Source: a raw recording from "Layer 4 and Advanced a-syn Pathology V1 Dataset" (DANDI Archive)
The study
Alpha-synuclein preformed fibrils, which seed Lewy-like aggregates, were injected into mouse primary visual cortex (V1). Neuronal calcium was then imaged in vivo to follow layer 4 activity 3-6 months after injection, and activity in another mouse line at an advanced stage of pathology.

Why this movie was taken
It is one of many runs in the collection, not chosen for what it shows. Live Scnn1a-Cre:GCaMP8s mouse 1778, V1, 4 months after injection; the file does not say whether it received fibrils or was a control. The run is labelled DG, read as drifting gratings; stimulus times are not stored. Two-photon imaging of GCaMP8s, mainly in layer 4 excitatory neurons: brighter when they fire; aggregates are not labelled. Left: fluorescence, fixed contrast. Right: same field, dF/F against each pixel's 30th percentile in the clip, black 0% to white +148%; fine speckle is noise, embossed edges are tissue motion. Raw frames 669-1268 of 1500 at 10 Hz, 4 averaged per frame (0.4 s), 150 frames; clip clock 0-59.6 s. Averaging blurs fast events. Frames rigidly aligned (largest shift 4 px), resized and smoothed; bleaching uncorrected. Spatial scale unknown; depth not given; picture may be rotated or mirrored.

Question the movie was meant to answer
Which cells in the field change in fluorescence during the visual stimulation run, when, and how are these changes distributed across cells and time?

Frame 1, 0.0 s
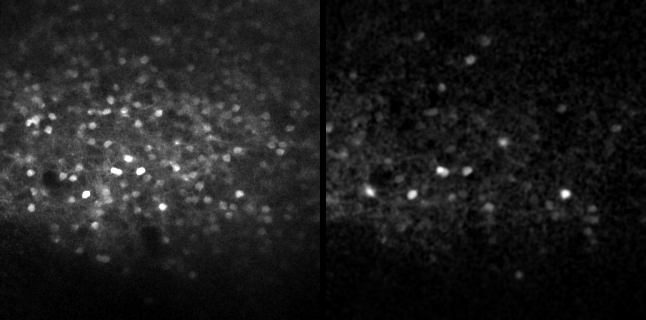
Layer 4 excitatory neurons of primary visual cortex fill the band of small round somata crossing the field, set in a haze that probably comes from their dendrites and axons plus out-of-focus cells. From other work, these neurons receive visual input from the thalamus, amplify it through recurrent excitation and are held in check by local inhibitory cells, which this label should largely miss. Spikes open voltage-gated calcium channels; calcium binds GCaMP8s, and fluorescence outlasts the spikes while calcium is cleared. Drifting gratings should recruit different subsets by orientation and direction, and the study asks whether synuclein pathology alters that recruitment, although this animal's treatment is unknown. The dark round gaps among the somata are probably blood vessels.

The clip opens mid-run with activity already sparse and uneven. About five sites stand well above their own baseline, including two touching somata with a neighbor close by, and one isolated cell on the far side of the band; a few others are modestly raised. Most somata sit near baseline, including one of the brightest in raw fluorescence, just above the active pair, so resting brightness, which also reflects indicator expression, does not identify the active cells. Whether a grating is driving these cells or they are firing spontaneously cannot be told from here.

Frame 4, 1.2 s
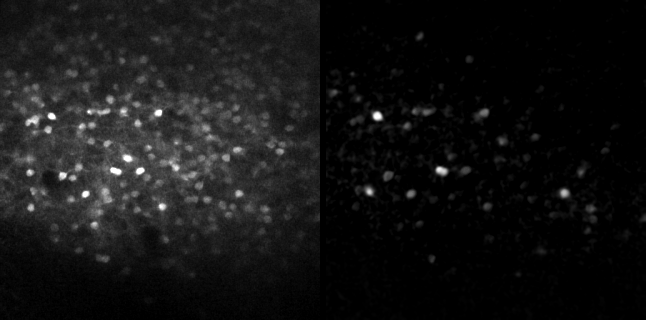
Activity is turning over cell by cell: a few neurons are recruited while others recover. One soma on the upper side of the band goes from weak at 0.4 s to among the strongest by 1.2 s, probably a burst of spikes loading it with calcium faster than pumps clear it. A neuron beside the dark vessel-like gap responds more weakly, first as a ring with a fine process, probably a dendrite, then as a more evenly filled soma as the process fades. That suggests cytoplasmic calcium rising first and nuclear signal following, though a small focus shift could also fill the ring.

Meanwhile the touching pair stays high, its neighbor and the isolated soma below the pair decay, and the isolated far-side cell dims slightly. The diffuse haze also falls by 1.2 s, consistent with less input and dendritic activity, although tissue movement in depth could contribute. This staggered timing argues against one synchronous population response.

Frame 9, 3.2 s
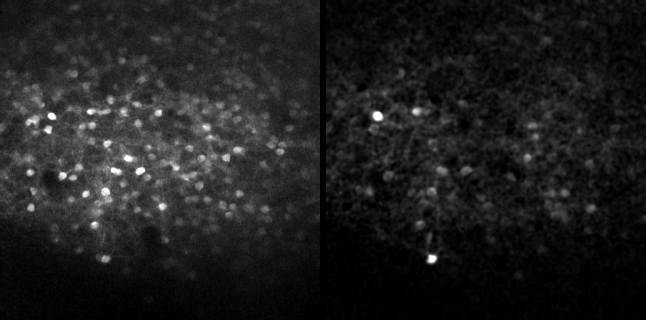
The network goes quiet and then re-engages as a population. Until about 2.4 s the active neurons mostly recover: the touching pair, the strong soma on the upper side of the band and the isolated far-side cell all fade over one to two seconds, as expected if firing slows and calcium is pumped out, and the haze sinks to its lowest. Between 2.8 and 3.2 s the haze rises across most of the band, fine processes emerge, and many somata rise modestly together. The upper soma fires again strongly, while the touching pair, active earlier, barely responds.

The strongest newcomer is an outlying soma at the band's margin, faint at 2.4 s and intense by 3.2 s, with thin processes, probably dendrites, lit toward the band. Such broad, fast onset fits shared input, perhaps a new grating or an arousal change, spreading calcium through dendrites and axons; a focus shift could contribute. Unlike the earlier turnover, this rise is largely synchronous, though still unequal across cells.

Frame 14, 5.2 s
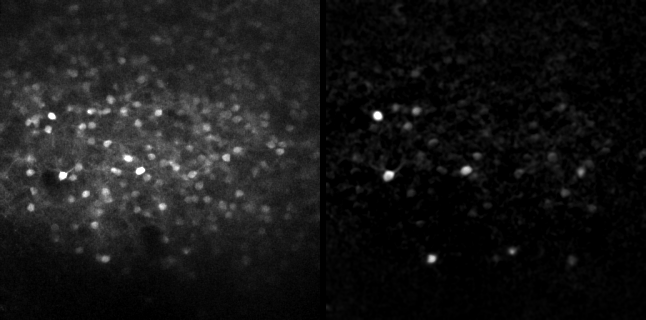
The broad recruitment gives way to a sparse set of strongly active neurons. The shared haze is high through 3.6 s, drops at 4.0 s, partly returns at 4.4-4.8 s and is low by 5.2 s, while most modestly raised somata recover. The upper soma stays intense throughout, but two neighbors that joined it around 3.6 s fade, so common input, if that began the event, did not sustain firing equally.

New recruitment is staggered. The neuron beside the vessel-like gap, only weakly raised until 4.4 s, jumps by 4.8 s with two processes, probably dendrites, lit from its soma; this looks like a burst, with spikes probably invading the dendrites. A central neuron climbs more gradually, and a second marginal soma and a far-side cell also rise.

In the outlying neuron, the process fades by about 4.4 s while the soma stays bright. Thin dendrites have more membrane per volume, so they probably clear calcium sooner; dwindling somatic spiking or slow nuclear calcium could hold the soma up.

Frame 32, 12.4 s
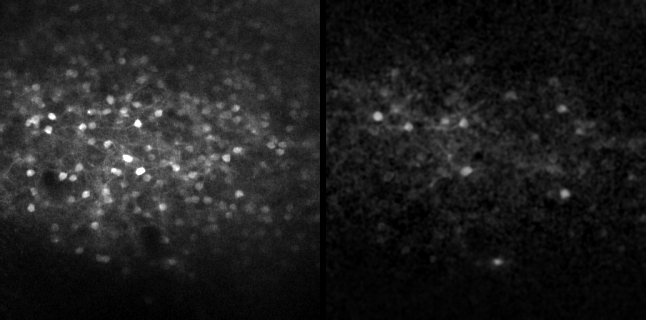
Layer 4 activity passes through new and returning neurons, then the network re-engages broadly. The neuron beside the vessel-like gap nearly recovers by 7.2 s, then fires again together with the upper soma at 7.6-8.8 s, so its activity is two bursts, not one slow decay. The outlying marginal soma does fade stepwise over several seconds, which suggests some continued firing and not clearance alone. The second bursts come with a weaker shared rise at 7.6-8.4 s, when haze and many somata lift and a neuron right of center shows a short process. By 10.0 s the haze is low, yet the isolated far-side soma that was strong at the start of the clip is intense again and a different marginal soma is emerging, so strong firing does not require a population event.

By 12.4 s haze and fine processes rise again, mainly around the upper and central band, probably shared input reaching dendrites and axons. The upper soma, near baseline at 11.2-11.6 s, rejoins with nearby somata, while the vessel-side and outlying neurons stay quiet: recruitment changes between events. The central neuron persists, but its neighbor's reappearances coincide with motion texture and may be focus changes.

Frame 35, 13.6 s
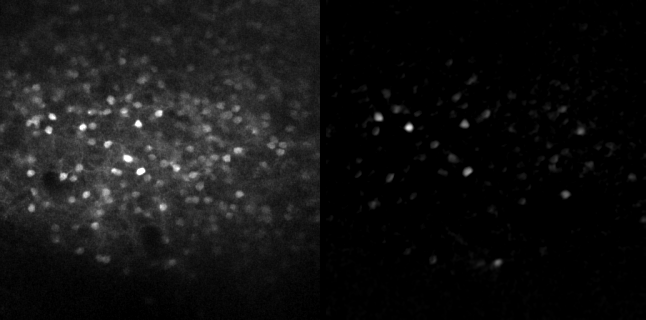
The shared event peaks and collapses, leaving a sparse set of active neurons. At 12.8 s haze and fine processes are still raised, and two nearby cells diverge: the upper soma peaks and then declines, while its neighbor toward the center, modest at 12.4 s, climbs past it and stays strongest through 13.6 s. Common input probably recruited both, with later spiking or slower calcium clearance keeping the second high. A far-side soma brightens sharply at 12.8 s, is still raised at 13.2 s and has fallen by about half at 13.6 s, probably a brief burst.

Processes near the central neuron and between upper somata disappear while the somata remain elevated, consistent with faster clearance in thin dendrites. The haze drops by more than a tenth between 13.2 and 13.6 s, outside the band too, while steady somata keep their contrast against it. That pattern fits loss of a field-wide signal in dendrites and axons better than lost focus, and a fast indicator could follow such a fall. Displaced edges show that the tissue also moved, so the vessel-side neuron's weak, lopsided reappearance is not clear recruitment.

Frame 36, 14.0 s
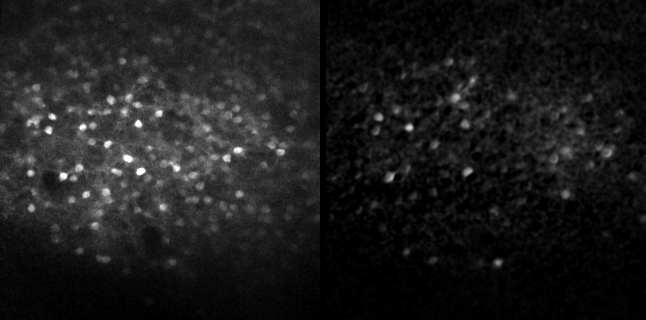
Layer 4 activity rebounds within 0.4 s, and new cells are recruited alongside those still recovering. Haze returns over much of the band, most strongly on its far side, and also in the tissue outside it. Steady somata do not gain contrast as this happens, so it is more likely renewed field-wide input to dendrites and axons than focus returning.

Individual cells change unequally, which also favors real firing. A soma in the upper central band, weak before, becomes one of the brightest, with thin processes, probably dendrites, running outward to a second bright spot. Several far-side somata also rise, two of them as rings. That pattern fits cytoplasmic calcium leading the nuclear signal, as suggested earlier for the vessel-side cell, although displacement can also brighten rims.

The vessel-side neuron is now clearly brighter in raw fluorescence, making renewed firing likelier than at 13.6 s, though its dark edge shows motion persists. The strongest cell at 13.6 s dims, while the central and marginal somata persist, so the new input, if shared, reaches a different subset.

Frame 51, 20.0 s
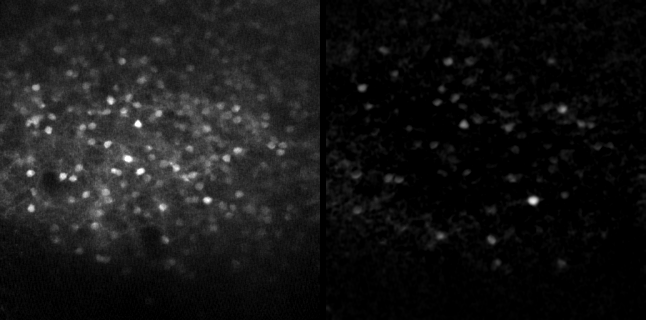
Layer 4 activity passes through successive small groups of neurons and ends with one dominant cell. The rebound peaks at 14.4 s. By 15.2 s three clustered upper somata, a vessel-side soma at the upper edge of the band, a central pair and the isolated far-side soma are strongly raised while the haze has dropped. Motion sharpens their edges, but the trio and far-side cell fade gradually and the edge soma stays high to about 18 s, favoring real firing. A soma beside the lower vessel-like gap joins at 16.4-16.8 s, then declines.

A neighbor of the far-side soma is modestly active at 16.8-18.0 s, surges by 19.2 s and is only slightly dimmer at 20.0 s, as the earlier cell recovers. These neighbors probably receive different input or differ in tuning; inhibition between them cannot be tested here. Haze returns at 16.0-16.8 s and 19.2 s, yet few somata surge with it, so shared input, if present, recruits selectively. The vessel-side neuron fires again around 18.0 s, with a short process, then fades. By 20.0 s the central neuron has nearly recovered, and the upper soma, sustained until 19.2 s, is dimming.

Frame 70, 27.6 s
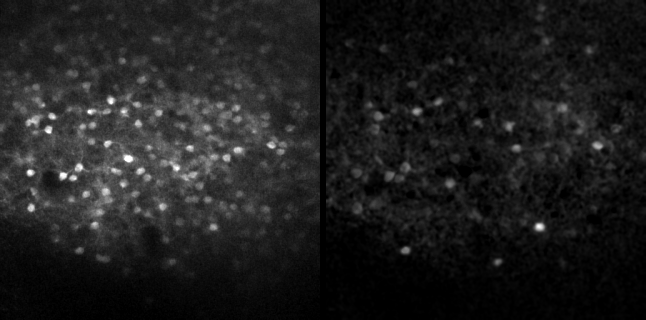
Layer 4 activity thins out, then returns in two broad episodes with overlapping but different participants. The neuron dominating at 20.0 s dims only slowly, is still moderately raised at 24.0 s and is near baseline by 26.4 s, consistent with dwindling spiking plus calcium clearance. The streaky texture at 22.4 s is motion, not population firing.

At 23.6-24.0 s haze and many somata rise. An upper soma becomes intense and fades over several seconds, while a central soma declines as its neighbor peaks at 25.2 s. By 26.4 s the field is nearly silent: haze is almost a fifth below its usual level, outside the band too, while steady somata lose only about 7% of their contrast. Most of this is therefore recovery and loss of shared dendritic and axonal signal, with at most a small brightness change.

By 27.6 s haze spreads again across the field and fine processes show in the band, suggesting renewed shared input. A lower far-side soma, weakly active since 24.0 s, surges to become the strongest. One marginal soma joins both episodes, whereas the first episode's strongest cell is only modestly raised. Different stimulus tuning could explain this; stimulus times would be needed to test it.

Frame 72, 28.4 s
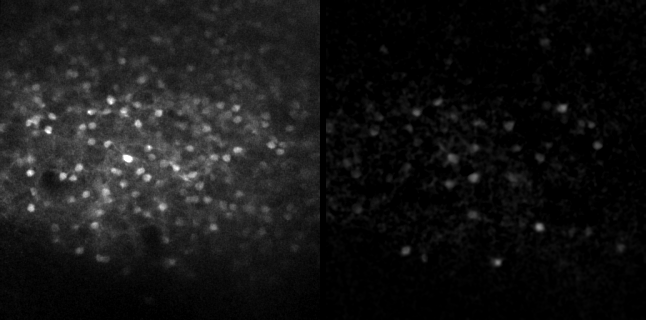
The second broad episode subsides within 0.8 s, and firing shifts toward a few central neurons. The haze falls first around the vessel-like gap and upper band, then almost vanishes from the far side by 28.4 s, lingering mainly in the center. The tissue outside the band darkens with it, as expected if shared input is waning over the whole field; steady somata lose about as little contrast as elsewhere in the clip, though a slight optical change cannot be excluded.

Individual cells do not simply follow that drop. The lower far-side soma that surged at 27.6 s dims in steps, as do an outer far-side soma and the cells near the vessel-like gap, consistent with slowing spikes and calcium clearance. Against this trend, a soma just right of center, weak at 27.6 s, rises by 28.0 s and holds, and the bright central soma climbs modestly; an upper far-side soma peaks at 28.0 s. These cells were probably recruited late or kept firing. A diffuse patch near the center appears at 28.0 s and weakens, perhaps local dendrites or an out-of-focus neuron.

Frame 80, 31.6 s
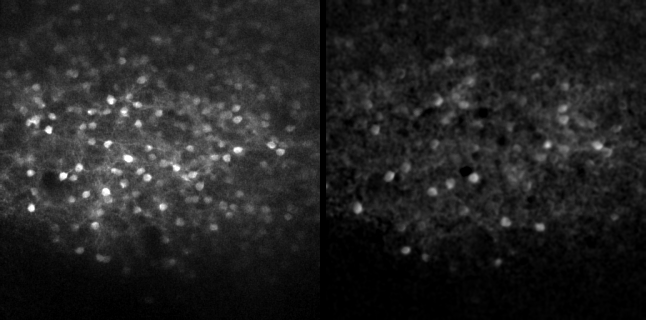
Layer 4 activity flares locally, falls nearly silent, then returns through a different set of neurons. At 28.8 s an upper central site lights with a thin process, probably a dendrite filling with calcium, and fine processes around it brighten; these are gone by 29.6 s. A few somata stay weakly raised at 29.6-30.0 s, as slower somatic clearance would allow. The haze is then about a fifth below its usual level while steady somata keep some 94% of their contrast, so this is mainly a loss of shared signal and not of focus.

Recovery is staggered. By 30.4 s an upper central cluster and the vessel-side neuron with its neighbor rise, and the vessel-side cell strengthens by 31.2 s. By 31.6 s haze is at its strongest so far, outside the band as well, and far-side somata, one with a short process, join a lower soma on the vessel side, while the lower marginal neuron active at 28.4 s fades. This probably reflects renewed shared input. A dark spot in the haze beside a rising central soma is the central neuron that was active early in the clip, now fluorescing below its own baseline; it is quiet, not displaced, and its neighbor's rise is real in raw fluorescence too.

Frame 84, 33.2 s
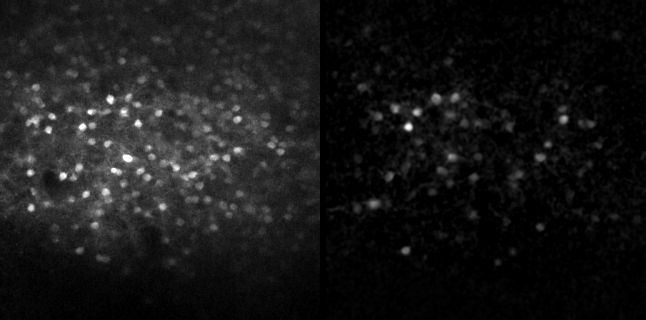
Layer 4 recruitment passes from the far side to the upper band on the vessel side, then the shared activity collapses. At 32.0 s, when more somata are active together than at any earlier time in the clip, the lower of two adjacent far-side somata and a nearby cell are strongest, and a diffuse patch right of center resolves into a soma-like spot amid brighter surroundings, probably dendrites or another neuron. By 32.4 s far-side haze falls and those cells begin to recover, while one upper soma surges, becomes intense by 32.8 s and holds through 33.2 s. Several neighbors rise with it. This local group probably shares later input, or feeds excitation among its members. Motion texture at 32.4-32.8 s exaggerates edges, but the somata remain well filled once it clears.

By 33.2 s most of the haze is gone, even outside the band, while steady somata keep their contrast, so shared input has probably waned over the whole field. Beside the vessel-like gap, one lower soma recovers as its neighbor brightens with a thin process. The central soma next to the quiet neuron dims over about a second, as clearance after its own burst would allow.

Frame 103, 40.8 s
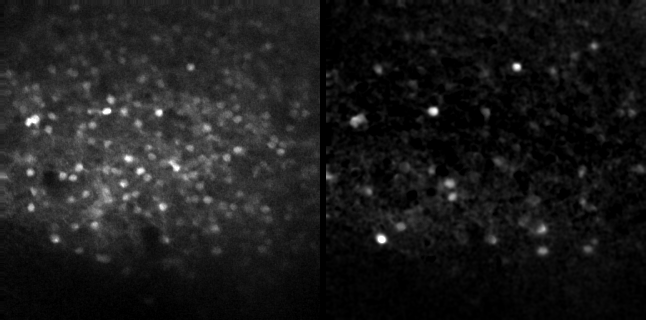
Layer 4 activity collapses, then returns as a sparse, more persistent group made up largely of different neurons. By 34.4 s only the upper cluster and a few others remain faintly raised; the haze is nearly a fifth down while steady somata keep almost all their contrast, so this is mainly decaying calcium. At 35.6 s a different upper soma and a vessel-side soma brighten with thin processes, probably dendrites. Haze spreads by 36.4-37.2 s, and another upper soma goes from weak at 36.4 s to the strongest cell in the field at 37.2 s, with a thin process along the band, then fades over about two seconds: probably a burst. Displaced edges make weaker responses here uncertain.

Two outlying somata on opposite margins become intense at 37.6-38.0 s and remain so through 40.8 s, suggesting sustained firing. The upper soma that lit at 35.6 s, its process visible again at 38.4 s, fades, while another upper soma climbs from modest at 39.6 s to among the strongest at 40.8 s. In a central pair, the second cell catches up with the first, and lower far-side somata rise.

A depth shift could help reveal the outlying cells and darken the upper band, but these opposing time courses favor real, staggered firing.

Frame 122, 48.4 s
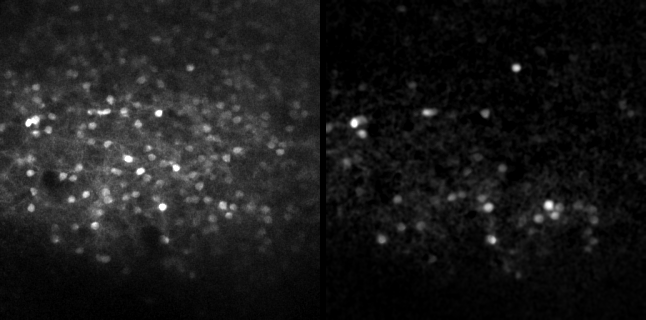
Layer 4 activity stays sparse, with a few long-lasting responders while other neurons turn over around them. The upper marginal soma, already intense at 40.8 s, remains strong throughout apart from a dip near 45 s, and dims only at the end. Nearly eight seconds is longer than GCaMP8s clearance alone should allow, so it probably keeps firing. The opposite marginal soma fades by 42.0 s but brightens again at 47.2 s, more like separate bursts.

A soma right of center goes from weak to intense by 42.0 s, with a halo of radiating processes, probably its dendrites. The halo is gone by 43.2 s, while the soma holds until about 44.4 s and then recovers. Lower far-side neurons build into a cluster: one leads from 42.0 s and neighbors have joined by 44.8 s, suggesting shared input or local excitation.

At 45.6-46.0 s several central somata rise together amid motion texture; most remain visible at 47.2 s, supporting real firing, then fade. A soma at the vessel-side edge, moderately active before, becomes intense at 45.6 s and stays so through 48.4 s, a second sustained responder. Two lower central somata strengthen by 48.4 s.

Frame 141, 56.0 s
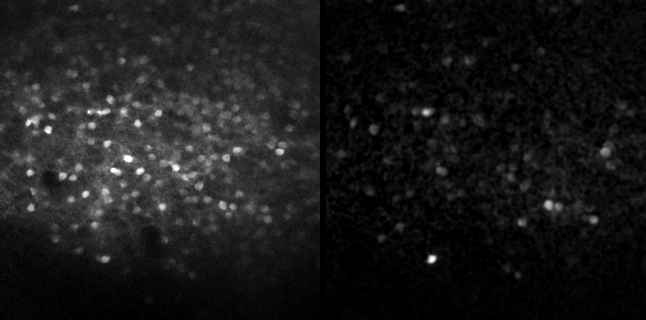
Layer 4 activity re-engages once as a group, then narrows to a few neurons. At 49.6 s the haze nearly vanishes, tissue outside the band included, yet active somata persist and steady ones keep their contrast, so shared input and not focus has probably lapsed. At 50.0 s haze returns centrally and several somata there surge within 0.4-0.8 s, suggesting shared input, then recover over several seconds. The long-active upper marginal soma fades stepwise to near baseline by about 54 s, so its sustained firing has probably ended; the soma at the vessel-side edge, intense since 45.6 s, weakens after 52.0 s.

The outlying lower marginal neuron that burst at 3.2 s, weak until 52.0 s, brightens by 53.6 s and dominates by 54.8 s, with thin processes, probably dendrites, lit toward the band. By 56.0 s the processes have almost faded while the soma stays intense, again fitting faster dendritic clearance. Little haze accompanies this, so the same cell that earlier fired within a broad rise can fire strongly without one. Two neighbors in the lower far-side cluster persist, dimming, and a far-side edge soma rises by 56.0 s.

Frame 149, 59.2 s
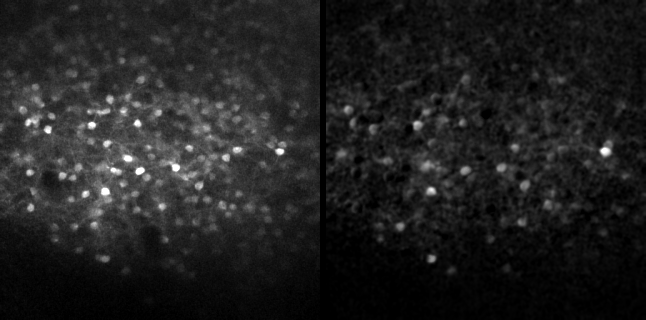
Layer 4 activity makes one last cycle from brief recruitment through quiet to a broad return. Haze rises over the band at 56.4 s as the central neuron that was active early in the clip brightens. The haze is largely gone by 57.2 s, yet that soma peaks then and fades slowly through 59.2 s, consistent with a burst followed by calcium clearance. The lower far-side cluster and the outlying marginal soma also recover gradually. The near-black field at 57.6-58.0 s includes tissue outside the band, but steady somata keep their contrast while the haze falls 10-15% below its usual level, so this is a lull in shared signal, not lost focus. Through much of the clip the haze has risen and fallen about every four seconds, a regularity that suggests a paced drive such as the gratings.

By 58.8 s haze returns beside a diffuse central patch, perhaps dendrites, and many somata rise. A lower central soma, previously near baseline, becomes intense in raw fluorescence too, and the far-side edge soma surges by 59.2 s, making real firing likely in both. Dark-edged neighbors, including one beside a brightened upper soma, show that motion inflates other responses. Shared input probably contributes, but recruitment remains unequal, and without stimulus times it cannot be assigned to a particular grating.

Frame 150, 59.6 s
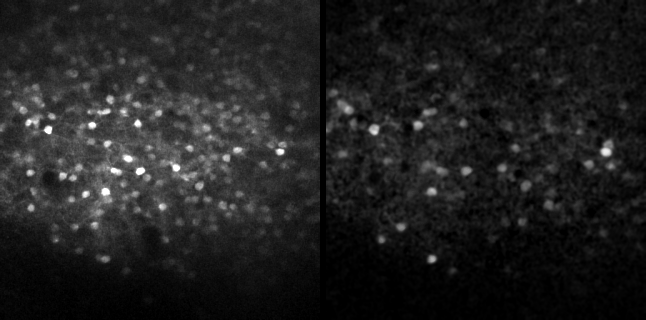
Layer 4 activity keeps spreading cell by cell after the broad return, rather than rising everywhere together. A soma in the upper band on the vessel side, modest at 59.2 s, becomes one of the strongest within 0.4 s. It also brightens in raw fluorescence, and a faint thin process, perhaps a dendrite, runs beside it, so a burst of spikes is likely. Neighboring upper somata resolve into adjacent responding pairs, and two cells near the far-side edge soma rise while that cell stays high, which could reflect shared local input or recurrent excitation.

Meanwhile the lower central soma dims slightly, as an early recovery would. The diffuse central patch weakens as a soma beside it becomes distinct; dendritic clearance or a small focus change could explain this. Most dark-edged shapes disappear as tissue motion settles, yet the strongest somata remain well filled, supporting real firing. The clip ends with recruitment still in progress, its trigger unknown.

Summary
Layer 4 excitatory neurons turn synaptic drive into spikes. The spikes admit calcium, which GCaMP8s reports until the cell clears it. From other work, thalamic input and recurrent excitation drive these cells, and inhibition limits them. Over 59.6 s, sparse activity passed among changing neurons. Around it, the shared haze, probably from dendrites, axons and out-of-focus cells, rose and fell over the whole field, roughly every four seconds.

Haze peaks came near 3.2, 7.6-8.4, 12.4, 14.4, 16.8, 19.2, 23.6, 27.6, 31.6, 37.2, 40.4, 44.0, 47.2, 50.0, 56.4 and 59.2 s, the largest at 31.6-32.0 s, each with unequal, only partly overlapping participants. Lulls near 2.4, 13.6, 21.2, 26.4, 29.6, 34.4, 49.6 and 58.0 s lay between some of them. Steady somata kept 93-100% of their contrast while haze fell 10-20%, so these lulls were mainly loss of shared signal, not of focus. Some responses lasted a second or two. Others were prolonged, notably in the upper marginal soma, intense from about 38 to 48 s and near baseline by 54 s, and in a vessel-side edge soma, intense from 45.6 to about 52 s. The clip ended with neurons still being recruited.

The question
The movie answers partly. About half of the somata that could be separated (142 of 263) rose at least 30% above their surround-corrected baseline at some time, a count that depends on the threshold. Typically 18 did so at once, from 3 at 26.4 s to 38 at 32.0 s. A few cells led at 0.0 s, central and upper cells at 12.4 s, a broader set with a lower far-side soma at 27.6 s, two opposite marginal somata and an upper one at 40.8 s, and upper, lower central and far-side edge cells at 59.6 s. Several cells, such as the isolated far-side, vessel-side and outlying marginal neurons, fired in separate bursts.

The haze rhythm has a 4.0 s period. The four other grating-labelled clips examined also showed power near 4 s, clearly in two and weakly in two, whereas a spontaneous run of this mouse a month earlier did not. In other work, V1 neuropil responds to gratings more reliably than single cells [PMC5519560]. The broad rises therefore probably follow the stimulus schedule, although the exact onsets, and which grating drove which cell, remain unknown. Motion makes weak responses insecure, as at 13.6 and 22.4 s, and averaging hides exact onsets. Tuning and any synuclein effect cannot be established.

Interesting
First, in the outlying marginal neuron, processes dimmed before the soma both at 3.2-4.4 s and at 54.8-56.0 s, while haze was not falling. Thin dendrites may clear calcium faster, or nuclear calcium may prolong somatic signals. I am moderately sure of the order, though the soma was at the display ceiling, and less sure of the cause. Faster imaging of several depths, with nucleus-excluded GCaMP, would test it.

Second, intense firing sometimes came with little haze, as in both marginal somata around 38-40 s and the outlying one at 54.8 s, although that last cell had also fired within the broad rise at 3.2 s. Such cells may have private input, distinct tuning or unusual excitability. I am fairly sure of the separation, but sparse haze at the margin could contribute. Repeated gratings with timestamps, running and pupil records would test it.

Third, one central neuron was active for the first 20 s, fell below its own baseline from about 25 to 37 s, even as the broadest rise surrounded it, and was active again by 46.0 s. Inhibition, mismatched tuning or a change in brain state could explain this. I am sure of the course and unsure of the cause. Stimulus times and inhibitory-cell imaging could separate these.

